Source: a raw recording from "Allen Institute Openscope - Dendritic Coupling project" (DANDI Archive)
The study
Awake, head-fixed mice, free to run on a wheel, watched Gabor-patch sequences or natural movies whose learned patterns were violated in later sessions. The collection was made to test predictive-coding ideas: does coupling between apical dendrites and somata depend on how well visual input matches prediction?

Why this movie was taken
It is one of many recordings, not chosen for its content. Female mouse 621603 (Rbp4-Cre;Camk2a-tTA;Ai93, 174 days), anteromedial visual area; GCaMP6f in layer 5 pyramidal neurons brightens as calcium rises. Two-photon planes recorded simultaneously: left, nominal 20 µm, aimed at apical dendrites; right, nominal 311 µm, aimed at cell bodies. Bright cells may ghost at the same spot in the other panel. Clip 0 to 44.41 s, 160 frames, about 0.28 s each (3 raw frames averaged, 10.7 Hz). Movies: 'flower' forward 0.8-9.8 s, reversed then forward 10.8-19.8 s; 'Touch of Evil' reversed then forward 20.8-29.8 s; 'worms' forward 30.8-39.8 s; 'Touch of Evil' reversed from 40.8 s; blank between. Running mainly about 4-13 s and after about 40 s. Motion-corrected and denoised by the authors; fixed contrast per panel, gamma 0.7, shrunk; scale not recorded; possibly rotated or mirrored.

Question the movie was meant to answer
When and where does calcium signal change in each plane, and does it relate to the other plane, movie direction or running?

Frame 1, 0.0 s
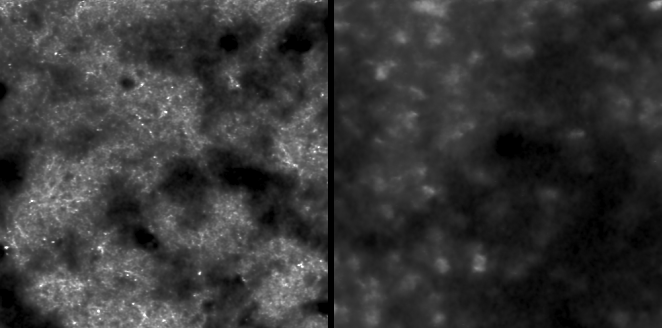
Layer 5 pyramidal neurons in this mouse's anteromedial visual area are being sampled at their two ends. Their apical dendrites climb to layer 1 and branch into tufts, which in other work receive much feedback and thalamic input, while the somata below integrate mainly basal input and fire. Backpropagating spikes carry somatic activity up into the tuft, and dendritic calcium spikes can drive the soma to burst, so the two compartments may act together or separately. The experiment asks whether that coupling depends on how well natural movies match what the mouse has learned.

At this moment the screen is blank, just before 'flower' starts, and the mouse is mostly still. In the superficial plane, fine GCaMP6f-filled processes form a dense felt with bright puncta, probably short dendritic segments or branches cut in cross-section; the dark gaps are probably blood vessels and the tissue they shade. The deep plane holds scattered, soft-edged patches, the plausible somata, with some short streaks that may be dendrites. Its large dark hollow is probably a vessel or its shadow.

No deep patch stands out strongly, which suggests modest activity, but one frame cannot separate resting calcium from indicator expression. It serves as the baseline.

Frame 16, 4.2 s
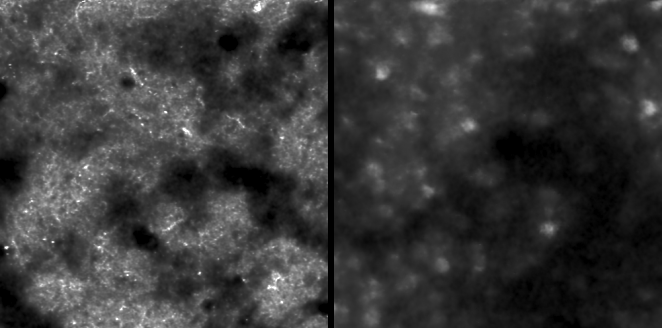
The layer 5 network is firing in sparse, brief bouts, with different cells and branches taking turns while most stay near baseline. At 0.6 s, late in the blank, several lower-left dendritic segments and an elongated deep patch in the same part of the field brightened together. The same set lit again at 3.1 s, during 'flower', so this looks like a recurring group rather than a chance coincidence. In between, at 1.1 s, a bright central dendrite and two upper-left segments rose with a soma near the top and another left of and below the dark hollow, and faded by 1.7 s. They began within about 0.3 s of film onset, so a visual response is possible. Around 2.2 s both planes were quiet; then at 3.1 s a cell at the top edge flared as an upper-right branch lit. The branch dimmed by 3.6 s, the soma more slowly, probably because thin processes clear calcium faster.

By 4.2 s several somata and branches are active at once, including a forked branch in the lower-right tuft whose connected segments lit together. Calcium spreading through one arbor, by backpropagating spikes or a local dendritic spike, would explain this. The brightest spots do not overlap between planes, which argues against ghosting, but no branch can be traced to its soma. Recorded speed averages zero until about 4.4 s, so this rise starts with or just before running, and arousal and film cannot be separated.

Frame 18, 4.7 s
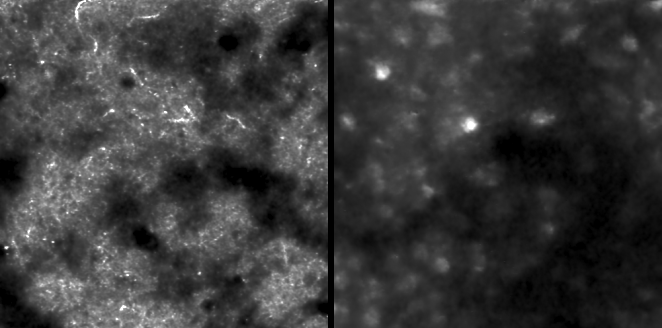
The active set of layer 5 neurons is turning over within half a second, rather than the whole population rising together. One soma beside the dark vessel-like hollow, only moderately bright at 4.2 s, rises steeply by 4.5 s and stays high, as a short spike burst would produce. By 4.7 s the upper-left soma and another at the upper edge of the hollow have joined it, while those near the right edge and in the lower field dim as their calcium clears.

The tuft changes on a similar timescale. The forked branch noted earlier has faded by 4.5 s, when a separate mid-right branch peaks; by 4.7 s a curved upper-left branch and a new central segment light up. The branches' quick fade probably reflects faster calcium clearance in thin processes, with their large surface relative to volume.

Overlapping onsets are compatible with somatic–dendritic coupling, but with many cells active they could be coincidence. Both 'flower' and running continue.

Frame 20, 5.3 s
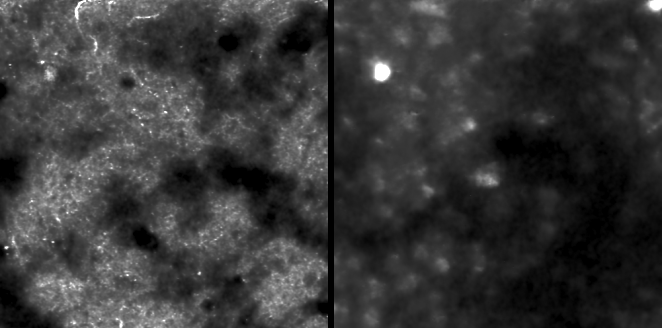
The layer 5 population keeps exchanging active members, and firing now concentrates in a few strongly driven cells. The upper-left soma climbs from moderate at 4.7 s to display saturation by 5.0 s and stays there, which fits a sustained spike burst adding calcium faster than it is cleared, though clipping hides its true peak. A soma below the dark hollow switches on by 5.0 s, and one in the upper-right corner brightens steeply by 5.3 s. Meanwhile the two somata bordering the hollow decay, probably as their bursts end.

Most of the tuft quiets: the central and mid-right branches fade by 5.3 s. The exceptions are a curved upper-left branch and short segments near it, which peak at 5.0 s as the upper-left soma climbs toward its own peak. A strong burst invading that cell's tuft would fit, although the branch cannot be traced. The other strongly firing somata have no obvious partner, perhaps because their tufts lie outside the imaged plane. The round superficial patch appearing at the upper-left soma's position is probably its ghost, not dendritic coupling.

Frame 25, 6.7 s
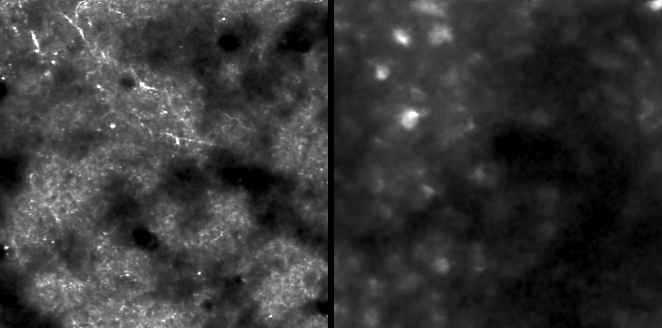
Layer 5 activity passes from one group of cells to another and ends in a near-simultaneous rise in both compartments. The saturated upper-left soma holds through 5.6 s and then declines over about a second, as expected once its burst ends and GCaMP6f unbinds calcium. The superficial patch above it fades somewhat sooner, still compatible with a ghost because clipping hides the soma's peak. Its neighbour switches on by 5.9 s and decays slowly, while the cell below the hollow returns toward baseline.

The tuft stays mostly quiet until 6.4 s, when a few segments begin to brighten. By 6.7 s, elongated segments light up from the upper-left region toward the centre, just as another soma in the upper left, barely raised at 6.4 s, flares and a patch near the top edge brightens. Shared input, or a spike burst invading one or more tufts, could explain this timing; dendritic spikes are also possible. The deep flare has no matching round patch superficially, so ghosting is unlikely, but the branches cannot be assigned to this soma. 'Flower' continues, and running speed is known only as 2.2 s averages, so the onset cannot be tied to either.

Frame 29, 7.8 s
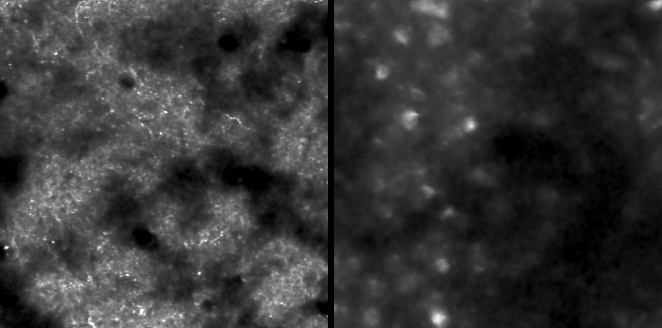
The shared rise in tuft and soma breaks apart, and layer 5 activity moves to other cells. The elongated tuft segments from the upper left to the centre are still lit at 7.0 s but largely gone by 7.3 s, whereas the soma that flared with them stays bright through 7.0 s and is still dimming at 7.8 s. Faster calcium clearance in thin branches could explain this mismatch, as could continued somatic spiking without tuft calcium entry, so different decay alone does not show uncoupling.

Meanwhile, a soma below and left of the dark hollow brightens at 7.0 s and is near baseline by 7.8 s, probably after a short burst. Another, near the bottom edge, climbs from 7.3 s. At 7.8 s the soma on the hollow's left flank jumps, and the mid-right dendritic segment that lit with it at 4.5 s rises again in the same frame, with two more segments left of it. A second joint onset makes coincidence less likely. One neuron's soma and tuft, or several cells sharing an input, would explain it. The mouse slows over this stretch, averaging 7 cm/s against 41 cm/s before, while 'flower' goes on, so these onsets do not need fast running.

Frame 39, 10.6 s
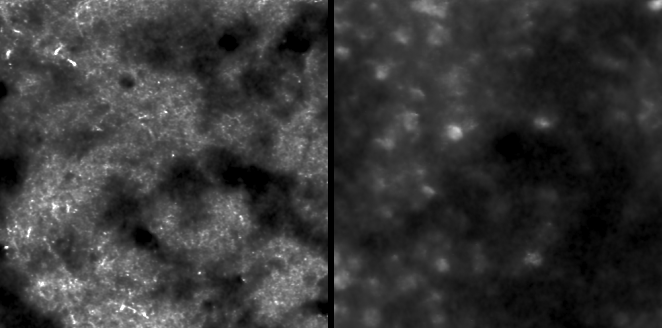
Layer 5 activity falls to a lull as 'flower' ends, then picks up in both compartments during the blank. The soma on the hollow's left flank saturates the display from 8.1 to 8.9 s and is nearly back to baseline by 9.8 s, consistent with a burst followed by calcium clearance. The mid-right branch peaks with it at 8.1-8.4 s and is largely gone by 8.9 s, their second joint bout after 4.5 s, which favours coupling although the two cannot be linked anatomically. At 9.2 s several lower-left and bottom tuft segments light while a soma at the left edge, low in the field, rises and peaks at 9.5 s. Both had brightened together at 4.5 s as well.

From 10.1 s a neighbour of the left-flank soma, distinct from the cell that just decayed, begins to fire. At 10.3 s the soma at the hollow's upper edge rises with a short central branch. By 10.6 s separate tuft segments in the upper left, lower left and bottom light together as several somata brighten. Scattered onsets suggest input shared by several neurons. Because the reversed film has barely begun, if at all, an offset response, spontaneous activity or running-related drive are likelier than direction.

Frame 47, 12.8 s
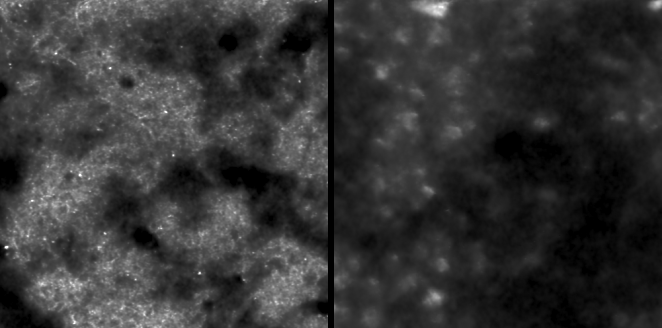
The burst of layer 5 activity peaks in both compartments around 10.9 s, then collapses into a quiet spell. By 10.9 s the lower-left and bottom tuft segments are strongly lit and three somata at or near the left edge have brightened. Most of these segments are dim by 11.5 s, though a few near the right edge light briefly until 11.7 s. Somatic firing meanwhile passes to a cell above the hollow's left-flank soma, which flares at 11.5 s and is near baseline by 12.0 s, and to a weaker one at the hollow's upper edge.

The tuft activity began before reversed 'flower', so the film's onset or direction cannot have started it, though it may have added drive. The lull at 12.0 s comes while film and running both continue, so neither sustains population firing here. At 12.6-12.8 s a bottom-edge soma and the top-edge patch brighten without a comparable rise in the tuft, perhaps because their branches lie outside this plane or their spikes fail to invade it.

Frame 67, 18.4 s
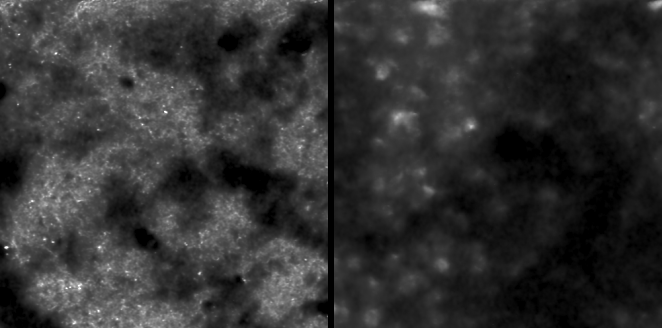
Layer 5 activity thins out after running stops near 13 s, then partly returns while the mouse is still. At 13.4-13.7 s, short segments in the lower-right and lower-left tuft light with a soma well below the dark hollow and another near the lower-left edge; the flaring soma is back to baseline by 14.8 s. The compartments then act apart. One upper-left dendrite lights from 14.2 to 14.8 s with no soma rising beside it, so it carries a local dendritic spike or belongs to a soma outside the deep plane. A lower-left soma brightens at 15.4 s with little in the tuft.

At 16.8 s the upper-right branch and the top-edge soma flare together, repeating their pairing at 3.1 s. They are far apart laterally, so this is not a ghost. The branch is dark by 17.3 s while the soma saturates through 17.6 s. By 18.2 s the left-flank soma fires a weaker bout and only one of its earlier partner branches rises, faintly; a mid-left soma follows at 18.4 s. Weak bursts may fail to invade the tuft: in V1, about 40% of layer 5 somatic transients are lost on the way there [PMC6974354]. Lower arousal may explain the lull, but this recovery shows running is not required. The film's reversal is not timed here, so a direction effect cannot be judged.

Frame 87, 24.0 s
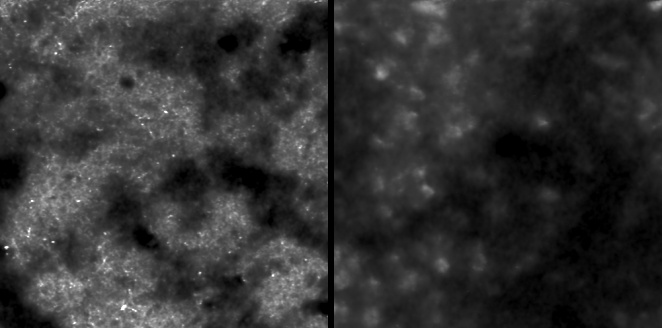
Layer 5 firing dwindles to single cells, then two soma–tuft pairings return. By 19.3 s the two somata active at 18.4 s have nearly cleared their calcium, and a second top-edge cell, next to the one that flared at 17 s, saturates the display while short tuft segments near the right edge brighten. Both fade by 20.4 s. At 19.6 s, just before the film ends, an upper-left soma fires and declines through the blank, so neither the film's end nor 'Touch of Evil' started its burst. This is the cell that saturated at 5 s, but the curved branch that lit then barely rises now. Its weaker burst may not have invaded the tuft.

Both compartments then stay quiet through 22.3 s, so the reversed film's onset evokes no obvious population response. At 22.9-23.2 s the soma at the hollow's upper edge flares with the same short central branch that accompanied it at 10.3 and 11.5 s. By 24.0 s lower-left segments and a tight bottom-edge cluster begin to light, and the left-edge soma that rose with this set at 9.2 and 10.9 s begins to brighten too. Repeated pairing favours coupling or a shared input over an isolated dendritic spike. The mouse is still, so running is not needed.

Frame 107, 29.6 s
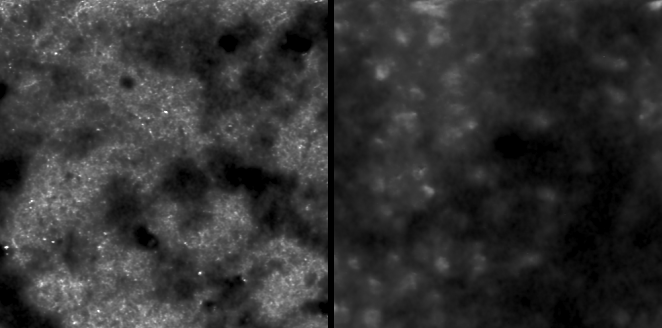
Layer 5 returns to sparse firing, with small groups of somata and branches active in turn and both compartments quiet by 29.6 s. The lower-left and bottom tuft set and the left-edge soma peak together at 24.3 s. By 24.6 s the soma at the hollow's upper edge brightens again with its central branch. The left-flank soma then fires weakly at 24.9 s and again at 27.7 s, each time without the branches that joined its stronger bouts at 4.5 and 8.1 s, as expected if only stronger bursts reach the tuft.

At 26.5 s two somata below and right of the hollow rise with lower-right and bottom-edge segments. At 27.1 s upper-left branches near the top edge light with the soma patch beneath that region, both of which had also risen at 6.7-7.0 s, while three other somata, near the left edge, left of and below the hollow, flare in the same frame. Shared input or backpropagation would fit. At 28.8 s a soma well below the hollow brightens again as lower-right and bottom-edge segments light, compatible with coupling but untraceable. The mouse is still throughout, and without a timed reversal a direction effect cannot be judged.

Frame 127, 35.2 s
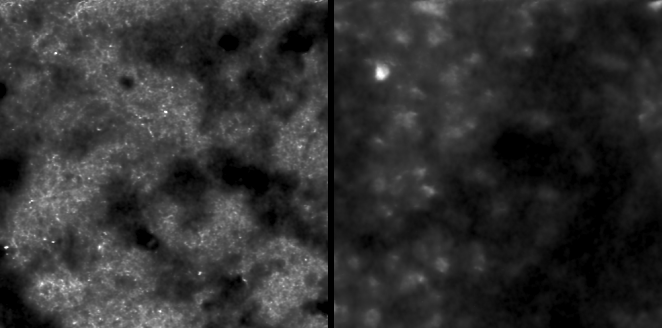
Layer 5 activity stays sparse across the change from blank screen to 'worms', as single somata or small groups fire bouts that mostly clear within about a second. At 29.9-30.4 s, in the blank, a top-edge cell and a soma left of and slightly below the dark hollow flare together, and the upper-right branch lights with them. Branch and top-edge soma have now risen together three times, at 3.1, 16.8 and 29.9 s, running or not, so they probably belong to one neuron or share an input. The branch again fades first. Because the bout began in the blank, 'worms' did not start it; spontaneous firing or a response to the previous film's end could have.

Early in 'worms', at 31.6-31.8 s, one thin upper-left dendrite lights along a continuous stretch while the somata are quiet, and it is dark by 32.4 s. It is the dendrite that lit alone at 14.5 s. Two bouts without a matching deep cell argue against ghosting and suggest local dendritic spikes or an unsampled soma.

A left-side soma and its neighbour then fire at 33.0-33.2 s, and the upper-left soma at 34.9-35.2 s, without a comparable tuft rise. The mouse is still, so running is not needed, and forward 'worms' recruits no broad response.

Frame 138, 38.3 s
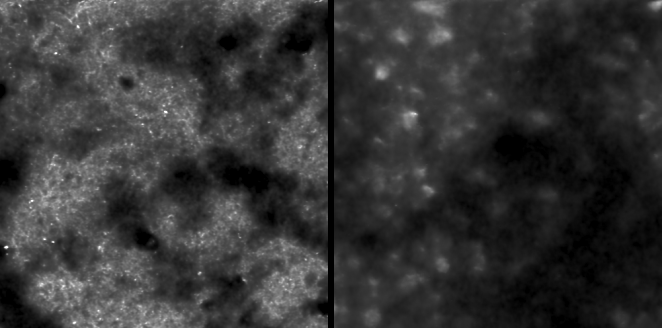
Layer 5 stays in its sparse mode under 'worms', with one brief moment at 37.1 s when both compartments brighten. The upper-left soma loses most of its excess calcium by 36.3 s, then holds a modest plateau. That could be low-rate firing, slow clearance or a brighter resting level.

At 36.9 s two widely separated somata, one near the left edge and one on the dark hollow's lower-left flank, are barely raised. They flare together at 37.1 s, with a weaker third soma on the left between them, and are nearly dark by 37.7 s, so each probably fired only a few spikes. A short upper-left dendrite near the top edge and a few scattered puncta light in the same frame and fade as quickly. The same three somata also flared together at 27.1 s, under 'Touch of Evil', so shared input is likelier than coincidence, and it is not tied to one film.

Firing then moves to a soma above and left of the hollow at 37.7 s, to a mid-left soma at 38.0 s and one near the top by 38.3 s, with little tuft rise. The film runs throughout and the mouse is mostly still, so neither a film onset nor running explains these events.

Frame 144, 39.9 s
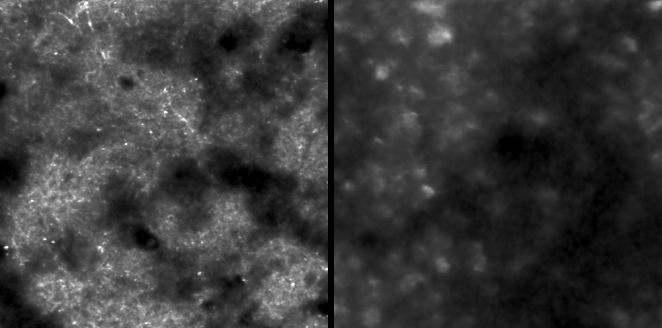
Layer 5 somata keep firing in turn, then part of the upper tuft activates abruptly. As the mid-left soma clears its calcium, the soma near the top of the upper-left field and the cell at the dark hollow's upper edge brighten briefly at 38.5 s. A lower-left soma peaks at 38.8 s, an upper-right one at 39.1 s and one near the left edge at 39.4 s. Each subsides within about half a second, consistent with short bursts and little shared timing, while the tuft stays mostly quiet.

At 39.9 s, arched upper-left branches and a thin central dendrite light together as the near-top soma brightens again. The same branches and soma rose together at 6.7-7.0 s and 27.1 s, so a recurring arbor, or group of arbors, is likely. The soma's smaller rise at 38.5 s brought only a faint rise in these branches, as expected if stronger bursts invade the tuft more fully; backpropagating or dendritic spikes would both fit. The mouse was still at 27.1 s and mostly still at 38.5 s, so the pairing does not depend on running, though the present onset falls near the end of 'worms' and the start of a run.

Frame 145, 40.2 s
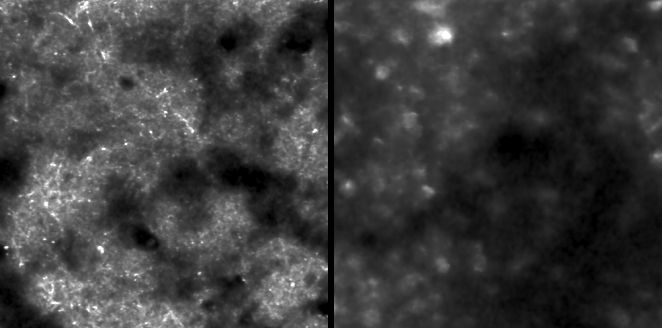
The tuft activation broadens into a rise in both compartments. The upper-left soma, moderately bright at 39.9 s, now saturates the display, consistent with continuing spikes adding calcium. The central dendrite lights along a longer stretch, with a short segment above it, while the upper-left arch stays lit. Tuft signal came close to its peak a frame before the soma did, but faster indicator kinetics in thin branches could produce that order without dendritic spikes coming first.

A second group joins within this frame: lower-left and bottom-edge tuft segments brighten along with a soma and an elongated patch near the left edge and another patch at the right edge. Much of this group lit before, at 0.6 s in a blank and 3.1 s during 'flower', both times with the mouse still. It is a different set from the lower-left branches of 9.2-10.9 and 24.3 s. Running or arousal may enlarge the response here, since the film endings near 20 and 30 s, with the mouse still, drew no comparable tuft rise, but the earlier bouts show running is not required to recruit it.

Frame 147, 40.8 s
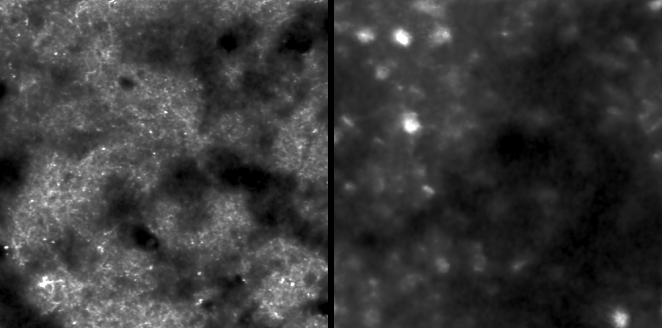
Layer 5 activity shifts from the tuft to the somata. The upper-left arch and central dendrite fade by 40.5 s and are gone by 40.8 s, while the upper-left soma that peaked with them is dimming more slowly, the same mismatch as after the 6.7 s event. Meanwhile its left-hand neighbour, a mid-left soma and one near the bottom-right edge brighten at 40.5 s and strengthen by 40.8 s, when a third cell in the upper-left row joins. Calcium that builds over successive frames suggests continued spiking rather than one brief burst.

Most of the tuft quiets during this recruitment, except a compact lower-left cluster that stays bright, probably adjoining branches of one arbor. Tuft input could have helped recruit these somata, but they may simply be different neurons whose own tufts lie outside the plane. Three of the four rises began in the blank, so reversed 'Touch of Evil' did not start them; running-related arousal remains possible.

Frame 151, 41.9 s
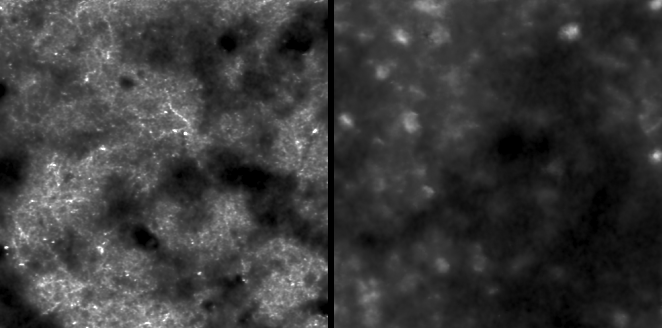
Layer 5 activity passes to a new set of cells, and tuft and soma signals rise together again. The upper-left row and mid-left soma dim through 41.3 s as their bursts probably end. The compact lower-left tuft cluster fades too, while a thin oblique dendrite beside it lights at 41.3 s and is fading by 41.9 s. A small soma in the lower part of the field rises at the same moment, but their timing differs at other bouts, so pairing is doubtful.

At 41.6 s a continuous central dendrite and a right-edge punctum light together with a soma near the top, right of centre, and patches at both side edges; the deep signals strengthen by 41.9 s. The lower-left and bottom segments brighten again with them, along with the elongated lower-left deep patch. This group, edge patches included, rose at 40.2-40.5 s, and much of it at 0.6 and 3.1 s with the mouse still, suggesting shared input that recruits the same neurons repeatedly. Backpropagation or dendritic spikes would fit, but no branch can be traced.

Reversed 'Touch of Evil' had already begun, yet its first onset drew no obvious population response while the mouse was still. Running may matter, though this is one comparison.

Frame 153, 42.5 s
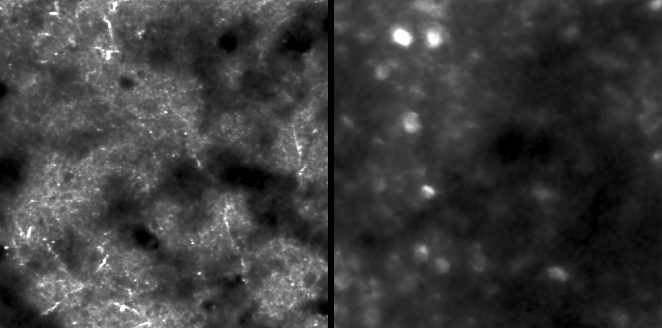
Layer 5 recruits one of the widest sets of tuft branches so far, in two steps, while somatic firing moves to new cells. By 42.2 s the central dendrite is fading, and continuous stretches of dendrite light in the upper left, near the right edge and in the lower right. At 42.5 s several separate lower-left and bottom segments join, together with the left-edge soma that rose with this same set at 9.2, 10.9 and 24.3 s. That soma has now accompanied these branches in every strong bout, so coupling or a common input is likely. An upper-left soma saturates in the first step; its right-hand neighbour and a soma left of and below the dark hollow flare in the second, as the top and edge cells dim.

Such scattered branches probably belong to several neurons sharing input. The upper-left dendrite lights a frame before the neighbouring soma rises steeply, and its thin, branching shape argues against ghosting, but faster indicator kinetics or backpropagation from another cell remain as plausible as a dendritic spike. At this point in the film's first showing, with the mouse still, the tuft was quiet; running may therefore contribute, though one repeat cannot show it.

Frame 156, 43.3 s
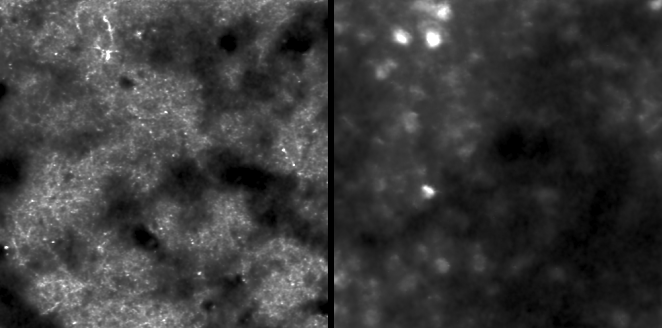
Layer 5's widespread tuft activation collapses within about half a second, but one dendrite and a few somata stay active. The right-edge and lower-right stretches are dark by 42.7 s, and most lower-left and bottom segments are gone by 43.3 s. The branched upper-left dendrite stays lit throughout, with a short segment to its right, and a fainter arched branch appears beside it at 43.0 s. Because the other thin branches clear their calcium so fast, this one probably has repeated calcium entry.

The saturated soma's right-hand neighbour is itself saturated from 42.5 s and holds, and the cell left of and below the dark hollow also stays bright, suggesting sustained bursting. The sustained dendrite lies nearly above that neighbour and the two plateaus match closely in time, which makes this cell a good candidate owner. The dendrite rose about one frame earlier and cannot be traced down, so backpropagation and dendritic spikes both remain possible.

At 43.3 s a top-edge soma flares and a few right-edge puncta light. Film and running continue through both the collapse and the new onset.

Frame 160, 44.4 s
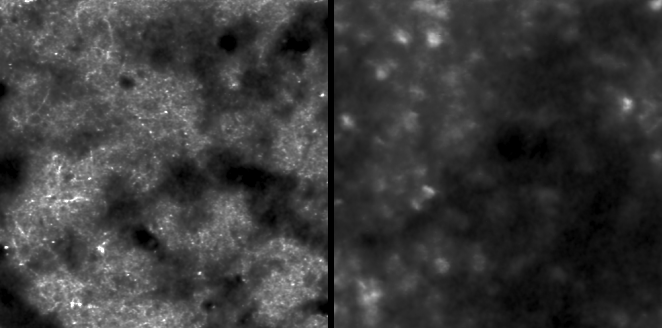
Layer 5 again trades one active set for another, and tuft activity returns to the lower left. The sustained upper-left dendrite loses most of its calcium by 44.1 s, while the saturated soma and its left neighbour dim more slowly, so their drive has probably ended.

A thin left-side dendrite and a soma just below-left of the fading cell beside the hollow rise together at 43.6 s, peak at 43.9 s and decline together. Their matched time course and similar lateral position make them a coupling candidate, but this is their only clear joint bout and no connection is visible.

By 44.4 s lower-left branches and a bottom-edge cluster light as left-edge, lower-left and right-side somata brighten. This is the group that lit at 0.6 and 3.1 s and again at 40.2 and 41.9 s: the tuft segments and the elongated lower-left deep patch match closely. The tuft set of 24.0-24.3 s, at nearly the same point in the first showing of reversed 'Touch of Evil', was a different one, so this is not a film-locked repeat. Recurrence in a blank, during 'flower' and at rest points to a stable group of neurons sharing input, whatever the film.

